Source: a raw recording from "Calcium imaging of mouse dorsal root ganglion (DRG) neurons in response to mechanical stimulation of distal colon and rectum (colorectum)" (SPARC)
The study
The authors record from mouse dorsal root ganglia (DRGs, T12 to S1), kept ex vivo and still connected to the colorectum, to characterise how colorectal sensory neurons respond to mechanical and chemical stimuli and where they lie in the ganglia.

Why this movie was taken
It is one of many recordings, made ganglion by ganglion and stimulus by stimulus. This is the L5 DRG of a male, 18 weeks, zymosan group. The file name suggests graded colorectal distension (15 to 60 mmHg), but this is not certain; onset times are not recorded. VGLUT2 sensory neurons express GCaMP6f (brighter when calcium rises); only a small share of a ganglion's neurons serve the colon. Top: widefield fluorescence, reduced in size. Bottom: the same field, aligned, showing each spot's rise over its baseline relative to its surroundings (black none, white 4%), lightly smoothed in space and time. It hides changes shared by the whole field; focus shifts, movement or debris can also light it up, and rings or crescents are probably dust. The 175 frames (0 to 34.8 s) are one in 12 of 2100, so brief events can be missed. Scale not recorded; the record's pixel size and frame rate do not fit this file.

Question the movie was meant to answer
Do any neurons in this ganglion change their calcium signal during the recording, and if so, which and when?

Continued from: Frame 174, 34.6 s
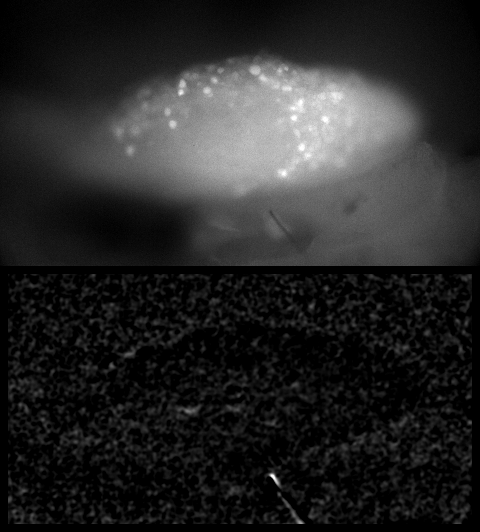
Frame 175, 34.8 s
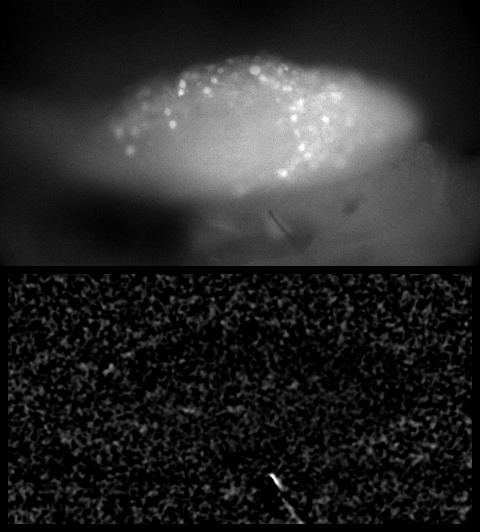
The neurons end the recording as quiet as they were at 34.6 s. Over this last 0.2 s the somata hold their places and brightness, and none in the upper margin or end band rises clearly above the mottling; any residue at the lower end-band neuron cannot be told from it. The mottling is coarser throughout, inside and outside the ganglion, probably because temporal smoothing has fewer frames to average at the end of the file, so it does not signal activity.

The line along the upper margin and the flat marks in the hazy middle weaken, and the mark beside the upper margin still lies on no visible soma. The streak at the dark fibre thickens slightly, as expected if it is still slipping over paler tissue. The ganglion lies within a small fraction of a cell body of where it began, as expected once all pull on the nerve has ended.

One neuron probably responded, from 28.2 s with decay to about 31.6 s, and no other visible soma shows a strong, sustained discharge. The steps in light and position suggest that four distensions were delivered, so the quiet probably reflects few or high-threshold colonic afferents here more than an absent stimulus.

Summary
Sensory neurons in this L5 ganglion send one axon branch to the periphery and another toward the spinal cord. Spikes set off by gut stretch can invade the soma and admit calcium, brightening GCaMP6f. Almost all visible somata stayed quiet for 34.8 s. One neuron in the lower end band brightened from 28.2 s, peaked near 29.1 s at almost 4% over its surroundings, and decayed with a time constant of about 1.4 s.

The preparation was probably distended four times. In four spells (5.8 to 10.4, 12.2 to 17.0, 18.6 to 23.4 and 25.0 to 30.0 s) the whole field dimmed by about 4%, even outside the ganglion, and the ganglion was pulled along its long axis, farther each time. It sprang back at each release. A similar preparation used 5 s pressure steps (PMC6513768). A shear-flow recording of the same ganglion shows a single long dim spell instead, so the pattern follows the stimulus. The strongest rise signals lie at a dark fibre slipping over paler tissue outside the ganglion, and are very unlikely to be neuronal calcium.

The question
Probably yes, for one neuron. It lies beside a bright soma in the lower end band, about 3 s into the fourth and apparently strongest hold. Its site moves with the tissue and its signal passes smoothly through the jump at 30.0 s, so optical dust and displacement do not explain it. A residue near 0.7% remains to the end and may be positional. It happened once, so a link to distension is plausible but unproven; spontaneous firing remains possible.

No other visible soma shows a comparable transient. Weak contrast steps in several bright somata, including the brightest, switch with the field's light and are not calcium. Weak, brief or out-of-focus responses could be missed. In that similar preparation only 7 of 791 colorectal afferents were in L5, all high-threshold, so sparse activity is expected. Zymosan's effect cannot be judged from one ganglion.

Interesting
1. The ganglion's shift along its long axis grows from hold to hold, to about 0.07, 0.17, 0.23 and 0.3 of a cell body, and mostly reverses at each release. Rising gut pressure transmitted through the nerve could do this; accumulating creep is an alternative. The movement is clear, its cause probable. Record colorectal pressure alongside, then repeat with the nerve slackened.

2. The responding neuron fired late in its hold instead of at the onset. It may be a high-threshold afferent reached only as the wall yields, or a spontaneously active cell. Confidence is low with one event. Repeat the top pressure several times and test whether the delay recurs.

3. Some somata glow steadily, far brighter than their neighbours. They may express more GCaMP6f, hold more resting calcium or simply lie in focus. The difference is clear, its cause not. Compare with a calcium-insensitive label at several depths, and use high potassium to check that quiet cells can respond.

